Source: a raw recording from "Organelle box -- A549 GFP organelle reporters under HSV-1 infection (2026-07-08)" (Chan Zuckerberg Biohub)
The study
Live A549 human lung adenocarcinoma cells, each well carrying one GFP-tagged organelle marker, were left uninfected or given mCherry-tagged herpes simplex virus 1 (HSV-1) at MOI 3 and imaged on a spinning-disk confocal.

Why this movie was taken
It is one of 32 infected fields (wells B4, C4) with the PEX3 marker; 18 uninfected fields (wells A4, D4) are the control. The collection records organelles, cell shape, nuclei and viral signal together over time. Nobody chose this field for what it shows, so it may be uneventful. Top left: GFP-PEX3 (peroxisomes), maximum projection that may not span the cells' whole depth. Top right: label-free phase, one plane. Bottom left: viral mCherry, which fills infected cells, one plane. Bottom right: Hoechst (DNA), one plane. Seven frames, at 0, 3, 6, 9, 12, 15 and 18 h after virus was added; 0.351 µm per pixel. Cells can move, divide or detach unseen between frames. Fluorescence is shown with gamma 0.7 and fixed contrast; the brightest parts can saturate. Bleaching, drift and focus are uncorrected. Fields of one well may overlap and are not independent replicates.

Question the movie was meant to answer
What, if anything, changes in the peroxisome marker, cell shape, nuclear DNA and viral mCherry signal over 18 h, when, and in which cells?

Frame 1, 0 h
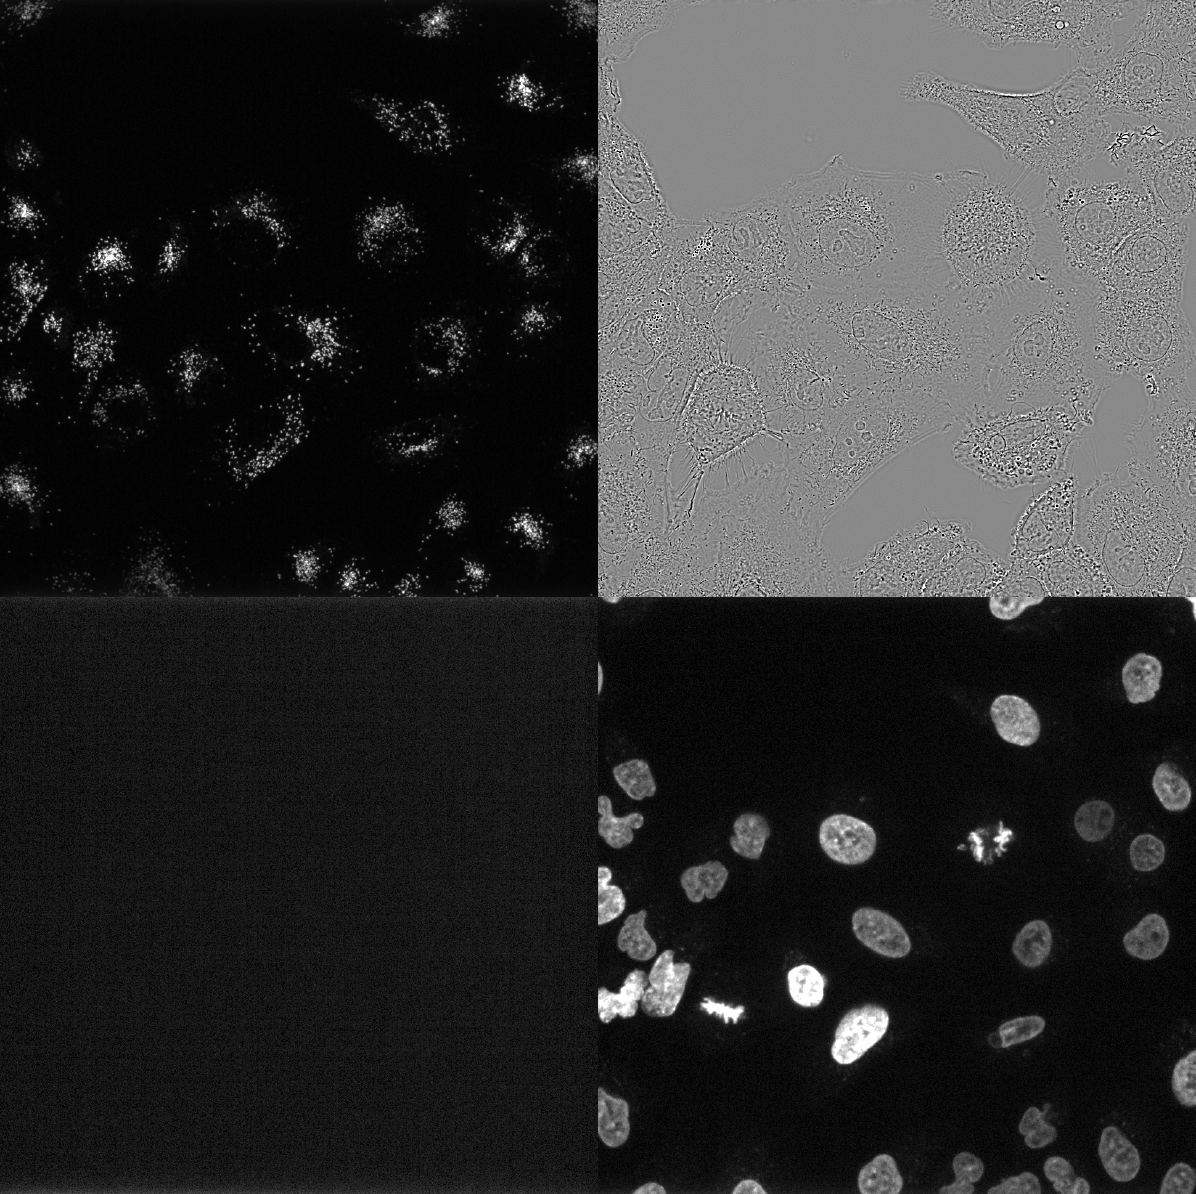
These A549 lung carcinoma cells are still at the pre-expression baseline: the mCherry panel holds only camera noise, so no cell has yet made detectable viral reporter. GFP-PEX3 sits in the peroxisome membrane, where PEX3 normally docks PEX19 to insert other membrane proteins. Peroxisomes oxidise fatty acids, handle peroxide and host antiviral MAVS signalling. In most interphase cells here they are separate puncta clustered beside the nucleus, probably gathered by microtubule transport toward the centrosome.

The cells are spread in a subconfluent sheet with open gaps, and most nuclei have textured chromatin with dark nucleoli; several are lobed, as is common in this cancer line. The population is cycling. One cell has a compact metaphase plate, and another has condensed chromosomes in irregular clumps, either prometaphase or a faulty mitosis. Both have rounded up on retraction fibres, and their peroxisomes are scattered through the cytoplasm, which helps share them between daughters.

At MOI 3, about 95% of cells should receive virus if infection is random. In other work, HSV-1 delivers its genome to the nucleus, builds replication compartments that displace host chromatin, and rounds cells; HSV-1 and the related cytomegalovirus have also been reported to increase peroxisome numbers. The movie tests whether, and in which cells, such changes accompany mCherry.

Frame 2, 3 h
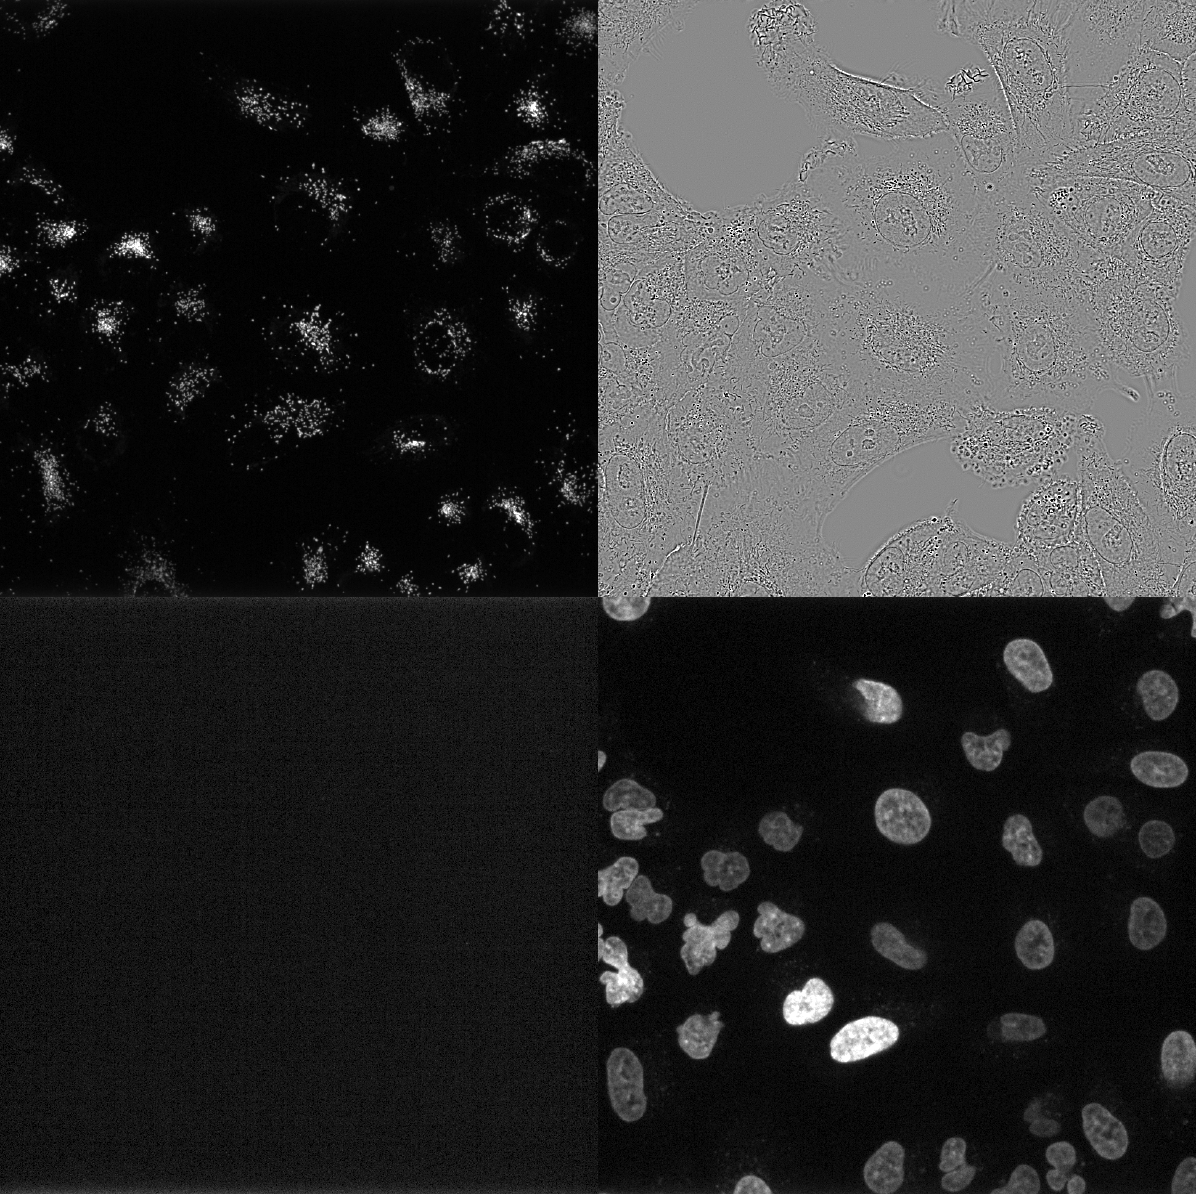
The infection is still silent in the mCherry channel, which remains at camera noise. At 3 h this fits entry and the earliest viral gene expression, with too little reporter to see, and shows nothing about which cells received virus. Nuclei keep textured chromatin, with no clear replication compartments.

The visible events look like ordinary host cell behaviour. The cells are still spreading into the gaps: open area falls from about 23% to 16% of the field, as it also does in uninfected fields that start with gaps. Both mitotic cells have left mitosis: no condensed chromosomes remain, and interphase nuclei, several lobed, lie where they were. The irregular figure was probably prometaphase rather than a lasting arrest; two nearby nuclei, one notched, are likely its daughters. The peroxisomes beside them are gathered again, as expected when interphase microtubules re-form. One elongated cell has probably crawled into the gap, its nucleus indented.

In a few cells on the opposite side of the field, peroxisomes now ring the nucleus instead of sitting in a one-sided cluster. Uninfected fields contain similar rings already at 0 h, so normal organelle positioning is the simplest explanation. Two vesicle-rich cells bordering the lower gap look more rounded, perhaps from stress, but without mCherry this cannot be assigned to HSV-1.

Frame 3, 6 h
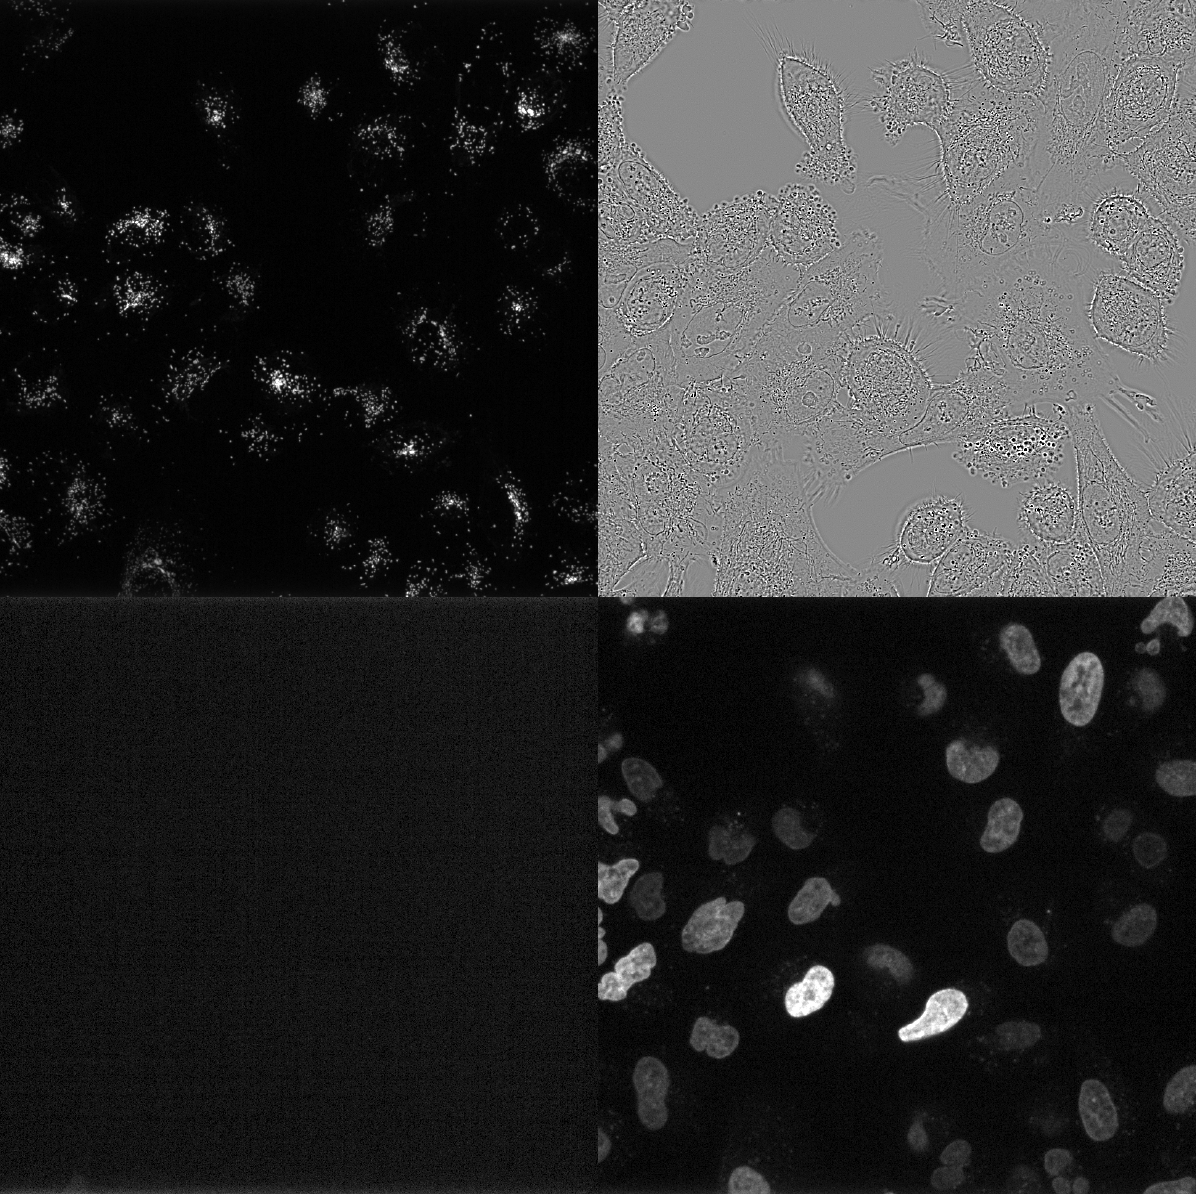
Many cells are now retracting, the first broad change in this field. Cells that were spread at 3 h have pulled in their edges, leaving retraction fibres anchored to the substrate, and several beside the upper gap are blebbing. Total open area has hardly grown (about 17%), so this is still shrinkage of individual cells rather than loss of the sheet. It fits actomyosin contraction with loss of adhesion. Uninfected fields imaged the same way keep spreading at 6 h, so imaging stress alone is an unlikely cause and exposure to HSV-1 a likely one, although mCherry shows no cell-filling reporter anywhere.

Two neighbouring cells whose peroxisomes ringed the nucleus at 3 h are among those that contracted. Their nuclei look smaller and dimmer, and their PEX3 puncta fainter; rounding out of the Hoechst plane could explain some of the dimming. A third ringed cell stays spread, so the ring does not reliably predict rounding. Peroxisomes remain discrete puncta, but the field's PEX3 signal per area of cell is already about 30% below 0 h, while uninfected fields have changed by less than 10%. Bleaching alone therefore cannot account for the loss.

One intensely stained nucleus has drawn out a tail, probably pulled or squeezed as its cell moved. No clear replication compartments are visible.

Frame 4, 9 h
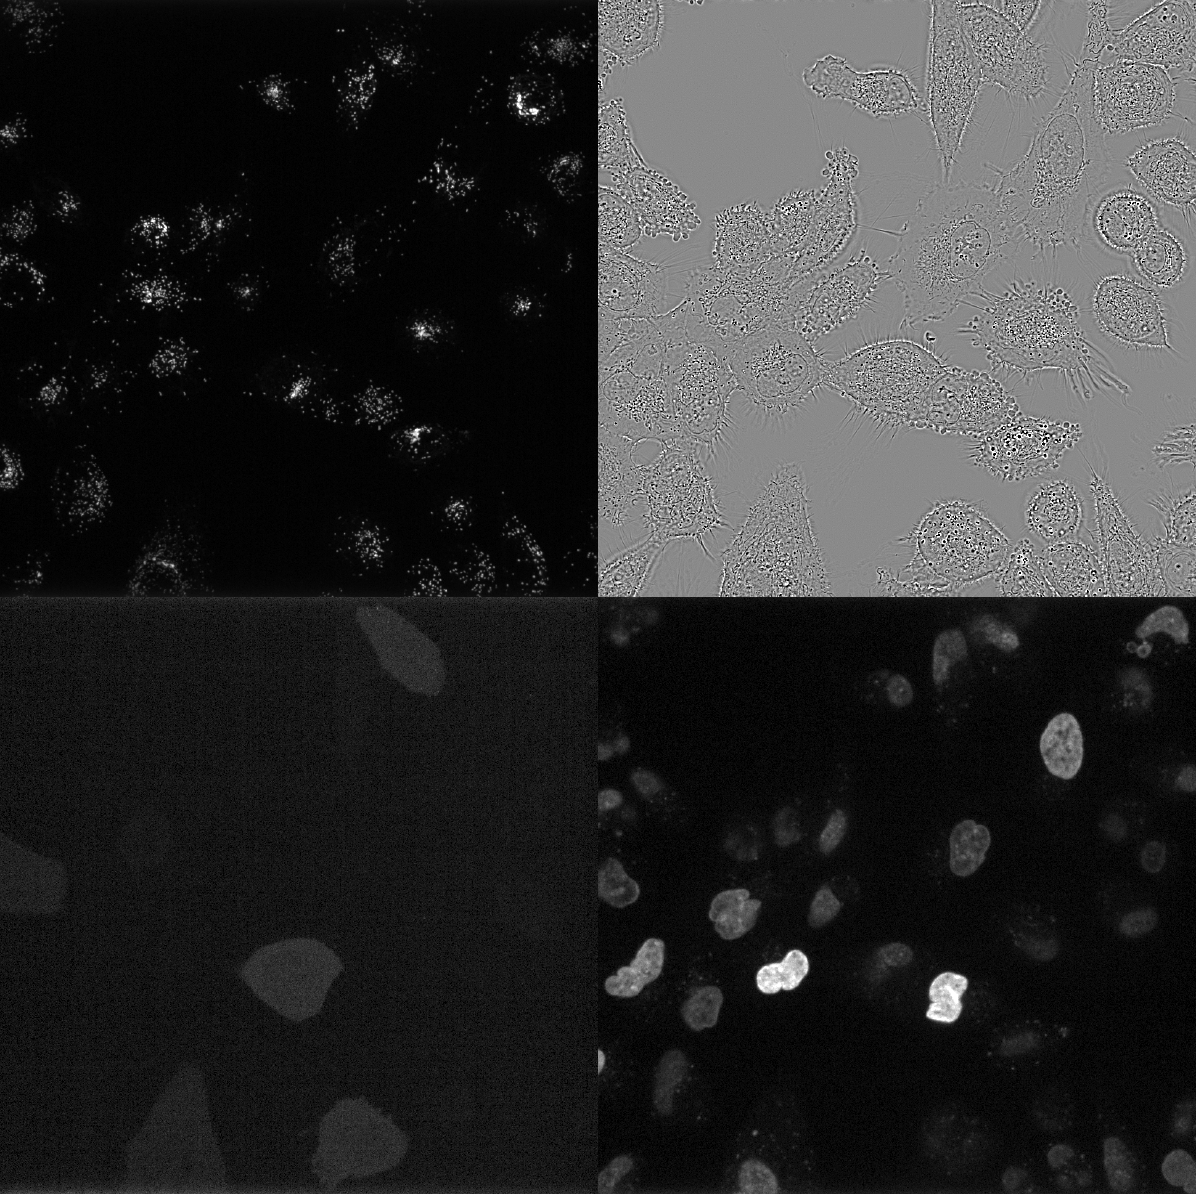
HSV-1 gene expression has now reached detectable levels in some cells: mCherry diffusely fills about five, with about four much fainter candidates. At MOI 3 most cells should have received virus, so this uneven start probably reflects different delays or blocks after entry; onset varied by more than 3 h between cells in another mCherry HSV-1 study [PMC5671993].

Contraction has spread faster than the reporter. Open area has grown from about 17% to 28% and more cells hang on retraction fibres, yet the tightly rounded pair and other shrunken cells lack clear mCherry, while some positive cells remain spread. Uninfected fields are still spread, which makes imaging stress a weak explanation and leaves silent or stalled infection, incoming virion proteins or neighbour signals.

Many nuclei are smaller or dimmer, including that of the central mCherry-positive cell. Uninfected nuclei also lose some Hoechst signal, but their outlines stay large, so the shrinkage belongs to this contraction, with rounding out of focus contributing. No clear replication compartments are visible. The tailed nucleus, in an mCherry-negative cell, is now folded and compact, so its tail was a passing deformation. Peroxisomes remain mostly discrete and perinuclear in positive and negative cells, but PEX3 signal per area of cell is now about 45% below 0 h, with no matching fall in uninfected fields.

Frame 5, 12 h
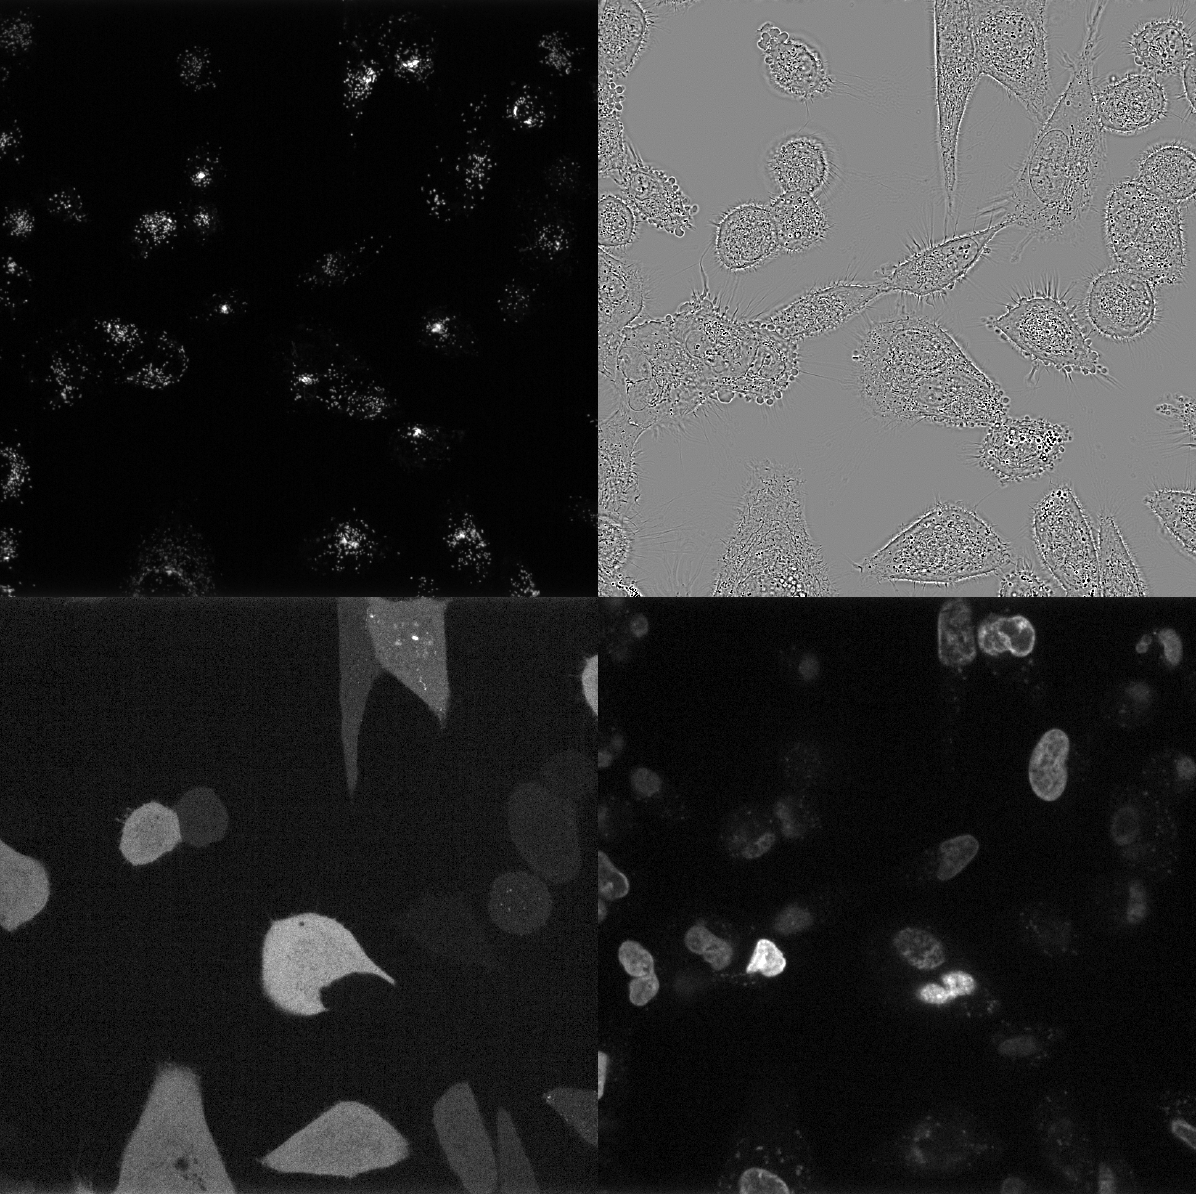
HSV-1 expression has both strengthened and spread. All five cells clearly mCherry-positive at 9 h are brighter, about half a dozen others are now clearly positive, and several more are faint. One faint 9 h candidate, a rounded cell, already matches the early positive spread cells, supporting staggered onset. A spread positive cell also holds mCherry puncta, possibly reporter accumulating in lysosomes.

Chromatin may now be responding. That cell's lobed nucleus has a bright Hoechst rim and darker interior, and nuclei of two other early mCherry-positive cells, one at the field edge and one in a broad spread cell, have begun to show a sharper rim. These are the first good candidates for replication compartments pushing host DNA outward, though a single plane cannot prove it. The two most intensely stained nuclei lie in mCherry-negative cells, one nestled in a notch of the bright central cell.

Open area has reached nearly 40%, but shape still follows the reporter poorly: some rounded cells lack mCherry, and one positive cell has changed from domed to angular and flatter, so rounding can partly reverse.

Peroxisomes look tightly gathered beside the nucleus in several positive cells, but negative cells show similar clusters, so this is not clearly viral. Fewer puncta are detected than at 9 h, not more. Mean PEX3 signal is higher in mCherry-positive than in negative areas, so the field's dimming does not simply follow reporter level.

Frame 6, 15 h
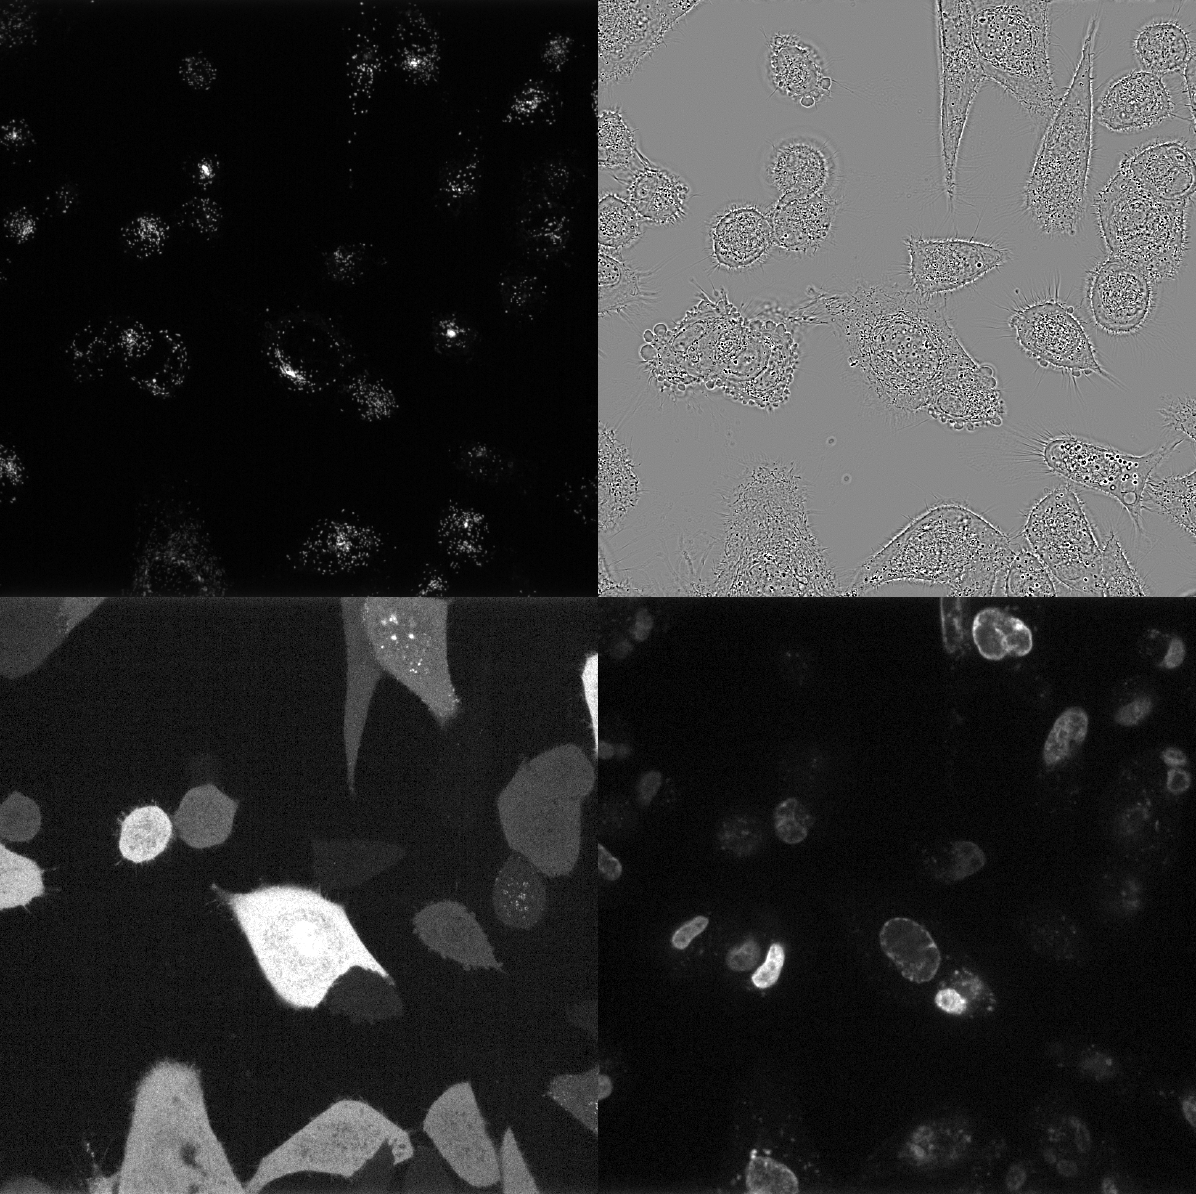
HSV-1 has probably moved into genome replication in at least three cells. The central cell's mCherry now nearly saturates, and its nucleus has swollen from textured chromatin, with a section near 200 µm², to a smooth oval near 380 µm² with a thin Hoechst rim and a dark interior. The lobed nucleus suspected at 12 h has enlarged, and the broad spread cell's nucleus has a clearer rim. All fit replication compartments pushing host chromatin outward, which in other HSV-1 infections accompanies compartment growth [PMC6832731], though viral DNA itself is not labelled.

Expression continues to recruit latecomers. The small angular cell with a tight peroxisome cluster is now clearly positive, so its contraction came before strong reporter. The intensely stained cell in the central cell's notch, mCherry-negative at 12 h, is now faintly positive, blebbing, with a more compact nucleus; it may be dying. A neighbouring clump blebs without clear mCherry, so detectable viral expression is not needed for blebbing.

In the central cell, peroxisomes have gone from a compact cluster to a crescent against the swollen nucleus with puncta around it. Nuclear expansion could cause this, or microtubule loss, which the viral protein ICP0 causes in other cells [PMC2882321]. Across the field PEX3 per area of cell is about half its 0 h value, unlike uninfected fields, with no sign of proliferation.

